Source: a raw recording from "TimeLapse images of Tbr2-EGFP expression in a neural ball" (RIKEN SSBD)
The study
Mouse neural balls (spheres of neural tissue) carrying a Tbr2-EGFP reporter were imaged live in an array of round microwells, probably a PMMA chip. Two stage positions, apparently of one run, were deposited: a control and one treated with DAPT, a gamma-secretase inhibitor that blocks Notch signalling.

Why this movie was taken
It is the DAPT-treated field; the control is a separate movie shown at the same contrast. Grey is EGFP fluorescence, reporting Tbr2, a marker of neuron-committed intermediate progenitors. Wells also have a faint background glow, and the corners are dimmer. There are 71 consecutive frames; the real interval is unknown because the records conflict (1 min, 5.2 min or possibly 1 h), so use frame numbers. DAPT dose, time of addition and pixel size are not recorded. Each frame is a maximum projection of planes 2-9 of a 9-plane stack, lightly smoothed, so depth is lost. Contrast is fixed, with no registration or bleach correction. A small abrupt image change between frames 24 and 25 occurs in both fields; its cause is not recorded (possibly handling).
Question the movie was meant to answer (inferred): how does Tbr2-EGFP signal in neural balls behave over time when Notch signalling is inhibited?

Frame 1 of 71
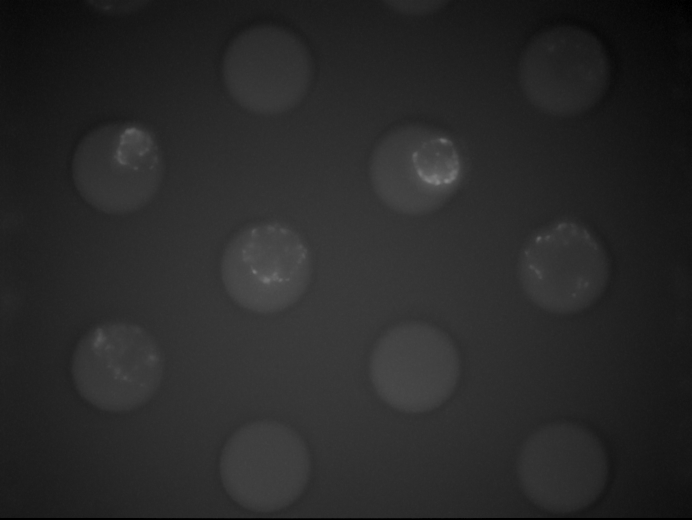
Each neural ball is a small piece of developing neural tissue, in which dividing progenitors and their differentiating progeny sit side by side. In the embryonic mouse cortex, radial glia are kept as stem cells by Notch: Delta-type ligands on committed neighbours trigger gamma-secretase to release the Notch intracellular domain, which drives Hes genes and holds back proneural factors. Cells that escape this signal switch on Tbr2 as intermediate progenitors, move basally and usually divide to make neurons. DAPT blocks the gamma-secretase cut, so it should push more radial glia into commitment, perhaps as a wave of new Tbr2-EGFP cells that later fades as progenitors are used up. Young neurons probably glow too, because in Tbr2-GFP mouse neocortex they passively inherit the reporter (PMC8313239).

At this first frame commitment is already under way, though whether DAPT has begun to act is unknown. Five balls contain clear Tbr2-EGFP cells, and weak specks show in two more wells: the faintest one and one cut by the field's upper edge. In the two most compact balls and a larger one, positive cells form a beaded rim around a dimmer interior, suggesting that committed cells lie toward the outside, as they would if the apical, stem-cell side faced inward. In the other two clear balls, positive cells are sparser and in broken arcs or scattered clusters. The remaining evenly glowing wells show no reporter cells, so they may be empty or hold EGFP-negative tissue.

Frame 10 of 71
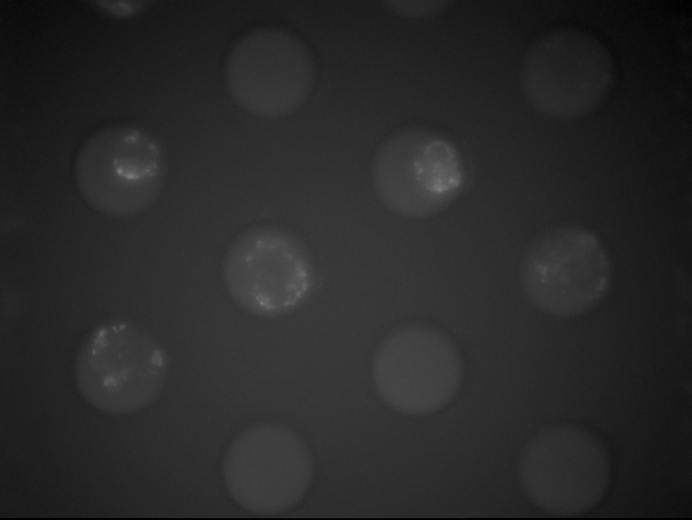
The balls are turning or rolling in their wells, so most of the change in Tbr2-EGFP pattern probably reflects which face is in view, not cells switching fate. In the smallest compact ball, the densest arc of positive cells lies along one side through frames 4 to 7, then along an adjacent side by frame 9, as if the ball had rotated. The larger rimmed ball blurs and re-sharpens, its ring shifting toward the opposite wall. The ball at the field's upper edge brings a dense patch of positive cells into view at frames 9 and 10, much too abruptly for new commitment. Motile cilia could drive such turning, as ependymal cilia drive fluid in the brain's ventricles (PMC9680496), but passive rolling would look the same.

Positive cells in the lower sparse ball now form tighter, brighter clusters, perhaps through reaggregation or new Tbr2 expression, although focus and orientation could explain this. The other sparse ball becomes more diffuse. With almost no change in total Tbr2-EGFP per ball since frame 1, a DAPT-driven wave of commitment is not yet evident.

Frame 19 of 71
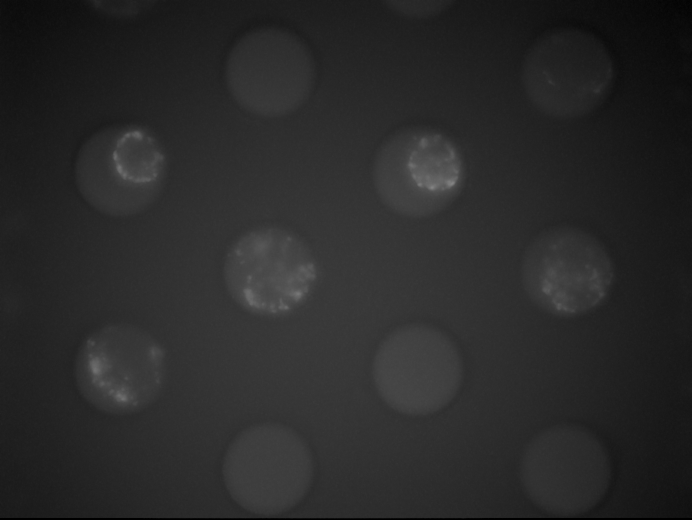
The committed cells keep being carried round as the balls turn, and they stay mostly at the tissue's outer edge. In the lower sparse ball, the clusters along one flank, at the base and on the opposite flank all shift anticlockwise, and by frame 19 the first two merge into a nearly continuous arc. That coordinated drift suggests the whole ball is turning, which weakens my earlier idea of reaggregation.

The smallest compact ball changes from a heavy one-sided arc to a thin, almost complete ring of Tbr2-EGFP cells, mainly between frames 15 and 19. Its dim centre persists in projection, so the cells may form a belt, or a shell whose caps lie outside the imaged planes.

Under this turning, total Tbr2-EGFP creeps up in all five clearly labelled balls, by about 3 to 5 counts averaged over each well since frame 1, while empty wells stay level. Slow commitment or growth could produce that; turning could add to it but should not favour every ball. It is not a sign of Notch inhibition by itself, because two of four balls in the untreated field gain more over the same frames (about 11 and 16 counts).

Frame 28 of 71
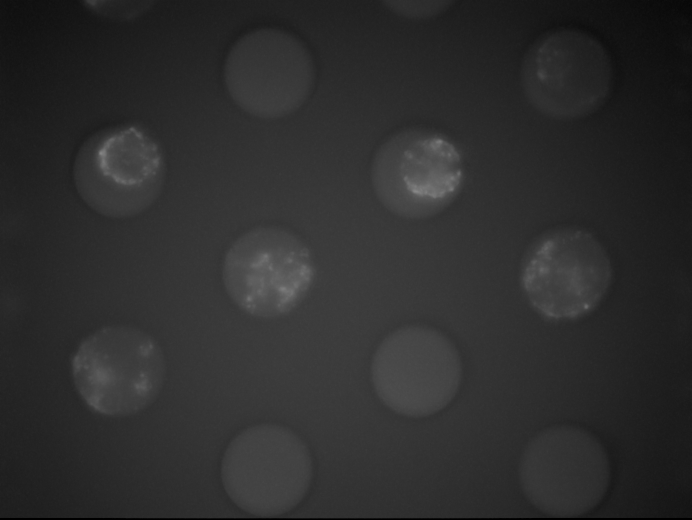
The balls keep turning, and this still explains most of the shifting Tbr2-EGFP pattern. The lower sparse ball reverses its turn: its arc stops drifting anticlockwise at about frame 20, then a cluster rounds the top onto the opposite flank while that flank's earlier cluster moves toward the base, both clockwise. A reversal fits passive rolling, or a weak and changing drive, better than steadily oriented ciliary beating. In the larger ball, the rim breaks up from about frame 22 and clusters cross the exposed face, as peripheral cells would when the tissue rolls.

The other sparse ball gains a broken rim along one flank and the base, mostly after frame 22. My label "sparse" therefore partly reflected its orientation, though some new commitment is possible. Specks in the faintest well nearly vanish, then reappear elsewhere, better explained by rolling than by reporter loss.

Both compact balls show gradually broader Tbr2-EGFP outlines. Growth or loosening could cause this, as could tilt, and Notch inhibition need not be involved. The slow gain continues in most labelled balls, reaching about 4 to 8 counts since frame 1, but no steep or synchronous commitment wave appears. The frame 24–25 disturbance lifts empty wells as much as the background, so it reports no reporter change, and the cell pattern carries on through it.

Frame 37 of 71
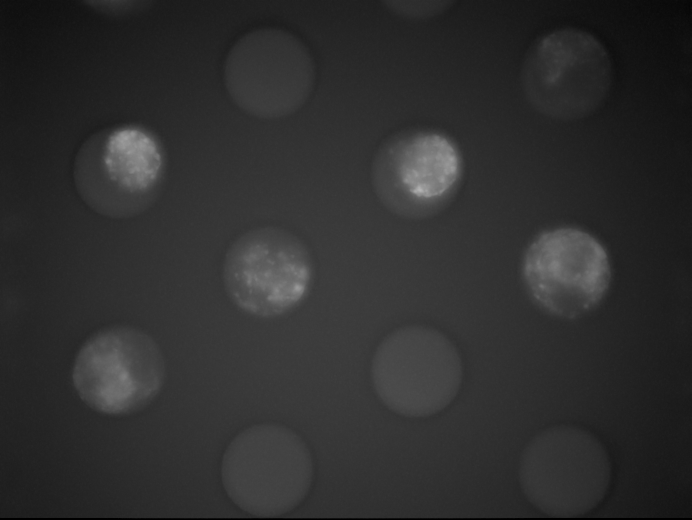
Tbr2-EGFP now rises steeply in five balls together, the first strong change that turning alone explains poorly. The smallest compact ball keeps its ring until about frame 29, becomes one-sided by frame 31, then fills with reporter-positive cells by frame 37. The other compact ball fills its face too, while the right-hand and lower-left balls gain a broad glow between discrete cells, mostly after frame 33. Since frame 28 these four gain about 17 to 29 counts averaged over the well, and the larger central ball about 10. Wells without reporter tissue stay level, arguing against brighter illumination.

This fits many Notch-released progenitors switching on Tbr2 over a short period, with EGFP accumulating in previously dim cells. The diffuse glow may come from weakly expressing or out-of-focus cells. Dim rounded zones persist in the right-hand ball, perhaps progenitor-rich or cavity-like regions. The untreated field makes normal maturation alone a weaker explanation: its four balls gain only 0 to 7 counts over the same frames. That is still one field against one, with the time of DAPT addition unknown. The faintest ball remains weak, and the upper-edge ball loses its sharp specks, so the response is not universal.

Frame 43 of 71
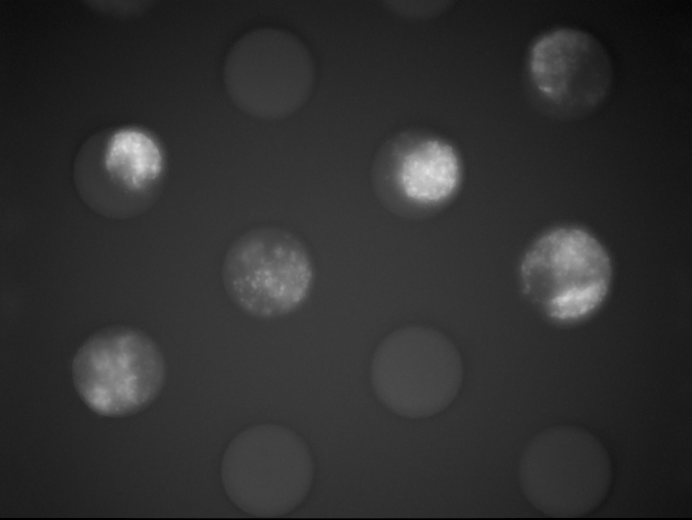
Tbr2-EGFP keeps accumulating, and the rise now reaches tissue that had lagged. Both compact balls brighten almost frame by frame, while wells without reporter tissue stay level. Individual positive cells merge into a nearly continuous glow, as expected if more cells join the lineage, though EGFP building up in cells already committed would look similar. The faintest ball also joins, with a patch that strengthens along one flank.

In the right-hand ball, a dense band of positive cells appears on the lower flank from frame 38 and sweeps to the base as it brightens. The neighbouring dim zone moves from the base up the opposite flank, so the two probably turn together as fixed tissue regions: one neurogenic, the other perhaps progenitor-rich or a cavity. Rotation may account for some of the band's brightening, but not for the ball's total, which more than doubles its gain since frame 37.

The larger central ball rises too, steadily but several times more slowly, and the part of the upper-edge ball in view dims. The balls therefore differ more in how much they respond than in when, which could reflect differing progenitor supply. In the untreated field no ball gains more than about 4 counts over these frames, against 7 to 48 here, so the steep rise is particular to the DAPT field, although other field differences remain possible.

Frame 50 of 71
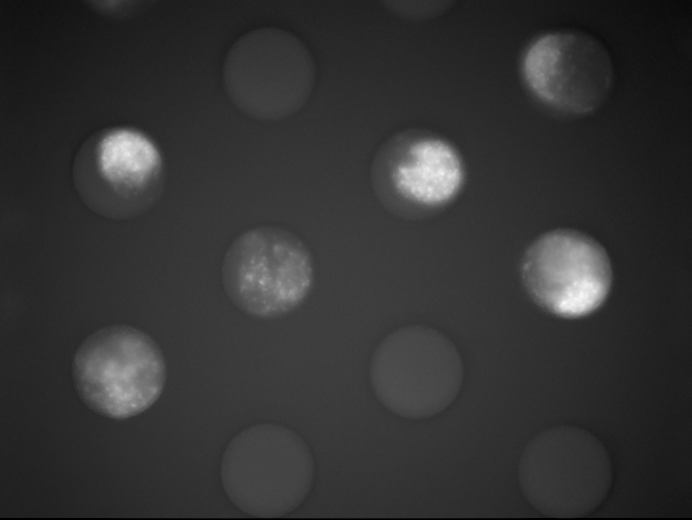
The neurogenic tissue goes on accumulating Tbr2-EGFP in all six wholly visible labelled balls, then starts to level off from about frame 48. The right-hand ball still gains most and the larger central ball least, though it too climbs slowly while keeping discrete positive cells. Commitment under DAPT therefore looks shared in time but very unequal in size. Over the same frames the untreated balls change by only a few counts.

Turning shapes the pattern inside each ball. In the right-hand ball, the dense band of committed cells contracts into a bright cap at the base, and the dim zone on the opposite flank gives way to smooth glow between frames 47 and 50. The zone probably turned behind out-of-focus positive cells; EGFP switching on throughout it is possible but would have to be quick.

The faintest ball's flank patch spreads and dims by frame 45, then returns brighter along the same flank by frame 50, leaving the other half weak. Its total signal merely pauses meanwhile, so the tissue turned rather than lost reporter. The ball looks regionally divided, perhaps into committed and progenitor-rich tissue. The smallest compact ball fills a former gap, while the other develops a notch from about frame 48, through tilt or uneven growth.

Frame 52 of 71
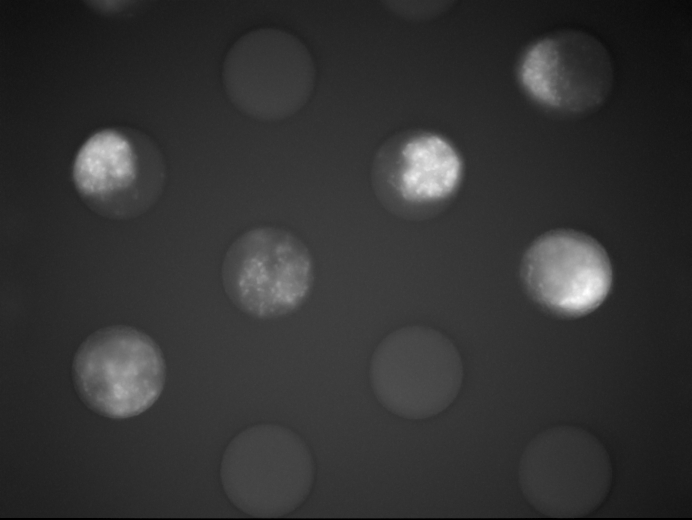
The committed tissue behaves as a cohesive mass. In the smallest compact ball, the whole cluster of Tbr2-EGFP cells moves from the top of its well to the neighbouring flank, about a quarter of the well's width and mostly by frame 51, then presses against that wall by frame 52. It stays bright and tightly packed throughout, so cell-cell adhesion, probably cadherin-based, is holding it together while it slides or rolls. Its dim fringe disappears from view, and a few faint specks show on the vacated side. They may be shed cells or the edge of reporter-poor tissue.

In the right-hand ball, the bright cap turns from the base toward the lower outer flank and loses its grain, as if those cells were moving out of focus. In the faintest ball, the positive tissue draws tighter against its flank while specks at the base fade, which tilt could explain. The central ball barely changes. With no shared rise across these two frames, movement accounts for the change better than new commitment under DAPT.

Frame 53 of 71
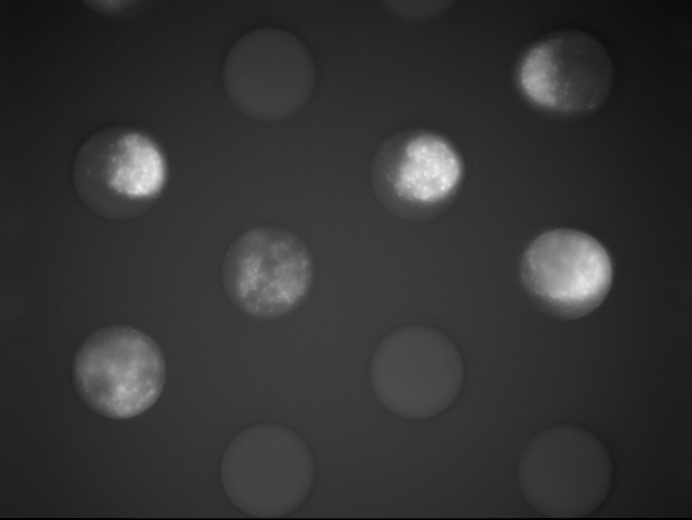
The committed tissue is being moved, not remade. Between these two consecutive frames, the left-hand compact ball's whole mass of Tbr2-EGFP cells shifts across its well, and the side it leaves drops to near the glow of the empty wells. Cells could hardly clear long-lived EGFP on one side and build it up on the other so abruptly, so the tissue has probably slid or rolled. Its dim, speckled fringe now faces the vacated side instead of the base, which suggests it also turned. Adhesion keeps the mass whole, and only a few faint specks lie apart. Convection, handling or beating cilia could each have driven it.

The other compact ball stays in place, so the whole plate was not displaced equally. In the right-hand ball, bright tissue moves inward and a dimmer zone appears at the base. A darker patch also shows on the lower-left ball's flank; both probably reflect turning. No shared Tbr2 rise appears.

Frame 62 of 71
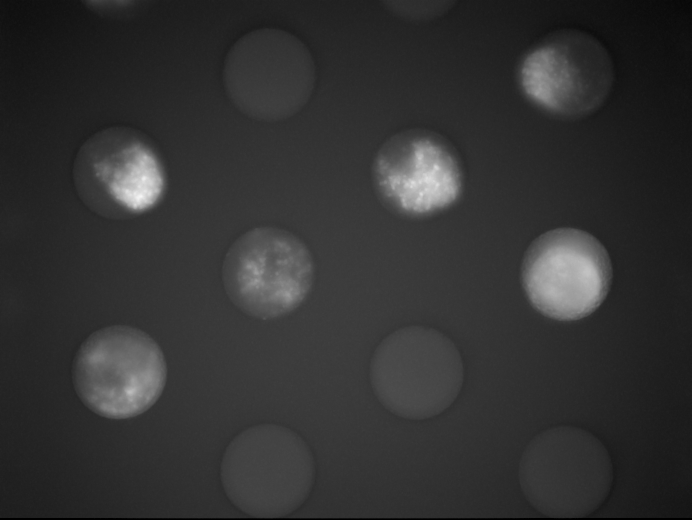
Reporter accumulation has levelled off: from frame 53 to 61 total Tbr2-EGFP stays within a few counts in every ball. One simple reading is that most progenitors able to commit have done so, with EGFP production now balanced by loss. Bleaching is a weaker explanation, because two balls in the untreated field are still gaining signal.

Within this plateau, one ball loosens its outline while turning drives most other changes. In the right-hand compact ball, the packed mass of Tbr2-EGFP cells becomes lobed: its fringe extends toward the opposite flank, the existing notch above it deepens, and by frames 61–62 discrete positive cells reach across the well. Rolling may be exposing an uneven surface, but cells could also be spreading or migrating apart, as young neurons can. My description of a cohesive mass was therefore too simple. This ball's total also begins to dip at frame 62. In the left-hand compact ball, the dense mass slides toward the base as its fringe shifts upward, which suggests slow turning.

In the ball at the far right, the dim border passes from the base, along the outer flank, to the top, so the tissue has probably rotated around an off-centre bright region. In the faintest ball, the positive flank broadens but dims while the total holds steady, consistent with tilt.

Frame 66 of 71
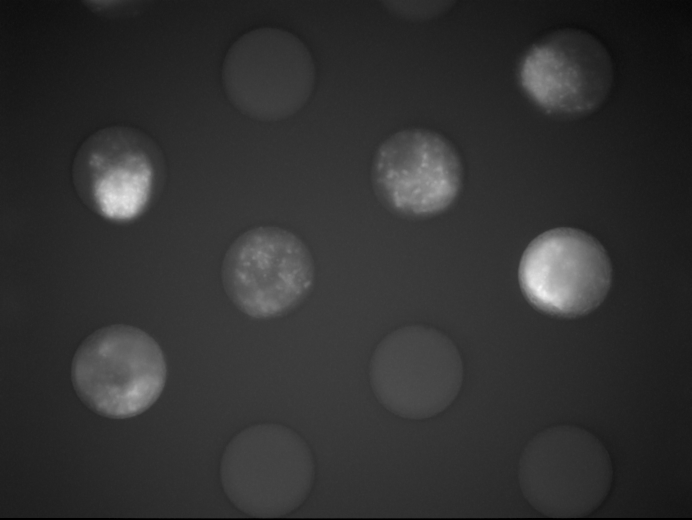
The committed tissue in the right-hand compact ball loses its Tbr2-EGFP rather than spreading it. From frame 62 to 66 the signal gained since the start roughly halves, although the positive area stays about the same. From frame 63 the same separate bright cells remain sharp and nearly in place while they dim, and the notch stays put. Turning, migration or drift out of focus should each rearrange or blur that pattern. Normal reporter turnover also seems too slow: GFP's half-life is about 26 hours (PMC13081926), so even at one hour per frame only about a tenth should go in four frames. Dying cells leaking EGFP are a plausible cause, since committed neurons can die in culture, but nothing here reports death. A physiological change that quenches EGFP, or tissue sinking below the stack, also remains possible.

The left-hand compact ball stays bright as its mass moves to the base and its fringe to the top, so uniform bleaching is not the main cause. The untreated field shows no comparable fall in these frames.

The far-right ball turns abruptly between frames 65 and 66, bringing a bright crescent to its inner flank. Discrete cells emerge along the base of the faintest ball. No shared commitment wave appears.

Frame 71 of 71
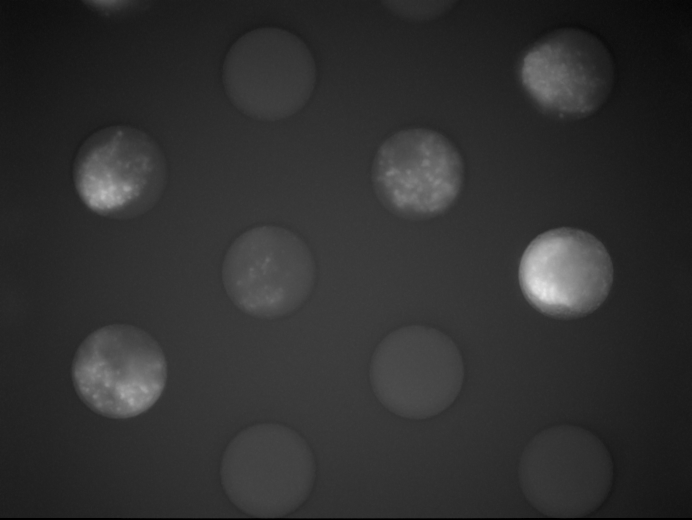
Loss of Tbr2-EGFP now reaches two more balls. The central ball falls from most of its peak signal at frame 66 almost to its starting level by frame 71. Its cells fade step by step, the flank facing the far-right ball first, until a few remain near the middle and base. The left-hand compact ball keeps turning, its mass moving from the base to the outer flank, then loses about half its gained signal between frames 68 and 71 and breaks into separate cells. The right-hand compact ball goes on dimming with its cells almost stationary.

Depletion of progenitors under Notch inhibition is a tempting reading, but stopping new commitment would leave EGFP already made, and that should not vanish within five frames even at an hour each. Three balls falling in succession makes chance rolling a weaker explanation for all of them, though it could contribute where the cells also move. Cell death or detachment is therefore a serious candidate, with nothing here to confirm it.

The far-right and lower-left balls hold their signal, so bleaching cannot explain the losses. In the lower-left ball, discrete positive cells appear along the base and outer flank, probably turned into focus. In the untreated field no ball collapses, and two still brighten slowly. The movie thus ends with neurogenic tissue persisting unevenly under DAPT.

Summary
Notch signalling keeps radial glia as stem cells. Blocking it with DAPT should release them into the Tbr2-positive intermediate progenitor state that leads to neurons. At frame 1, Tbr2-EGFP cells were few and lay mainly along the outer rims of the balls, around dim interiors. Through frame 28 the balls turned in their wells, one of them reversing direction near frame 20, while five balls gained signal slowly.

From about frame 31, all six wholly visible labelled balls brightened together, steeply in most, and levelled off near frames 48 to 53. The central ball rose over the same frames but least. Wells without reporter tissue stayed level, so this was EGFP accumulation, from new commitment, build-up in committed cells, or both.

Signal then held steady to about frame 61. Afterwards three balls lost it in turn: the right-hand compact ball from frame 62, the central ball from frame 67 and the left-hand compact ball from frame 69. The far-right, lower-left and faint balls kept most of theirs.

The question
Under DAPT, Tbr2-EGFP rose slowly, then steeply and almost in step (frames 31 to 50), reached a plateau, then collapsed in three of six balls. In the untreated field, shown at the same contrast, four balls rose at different times and more gently: none gained more than about 2.5 counts per frame averaged over its well, against up to 9.5 in the DAPT field. By frame 71 their greatest gains were about 11 to 47 counts, against peaks of about 28 to 120 with DAPT. Two were still rising at the end and none collapsed. This supports Notch inhibition enlarging and synchronising commitment. It does not show an earlier start, because two untreated balls began rising sooner. The evidence is one field each, with few balls, unmatched starting states and an unknown time of addition.

The late loss is not well explained by progenitor depletion alone. GFP lasts about a day (half-life about 26 hours, PMC13081926), and Tbr2-GFP is passively inherited by neurons (PMC8313239), so running out of progenitors should leave the glow in place for longer. Cell death, detachment or movement out of the imaged planes are alternatives. A one-minute interval would put the whole steep rise within about 20 minutes, probably too fast for new Tbr2 expression and EGFP maturation, so a longer interval seems likelier.

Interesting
1. Neurogenic tissue became one-sided. The initially faint ball had a bright flank beside a weak half (frames 50 and 53), and the far-right ball carried a bright cap (frame 50). An untreated ball also showed a bright flank (frames 24 to 37), so DAPT is not required. Committed and progenitor-rich cells may segregate, or the balls may contain different tissue regions. High confidence in the asymmetry, low in its cause. Test: whole-ball 3D imaging with Pax6, Sox2 and Tbr2 staining.

2. The right-hand compact ball first loosened (frames 55 to 62), then its positive cells dimmed almost in place (frames 63 to 71). Gamma-secretase also acts on N-cadherin, after ADAM10 cuts it (PMC7831172), so DAPT could alter adhesion independently of Notch, but blocking that later step need not weaken it. High confidence in the dimming, low in its cause. Test: add a live death marker and a constitutive nuclear label, and compare DAPT with dominant-negative MAML.

3. Neighbouring balls rose together but by very different amounts, about fourfold between the central and far-right balls. Progenitor supply, ball size or regional identity may set the size of the response. High confidence in the difference, low in its cause. Test: relate whole-ball EGFP to size and starting Pax6 fraction.

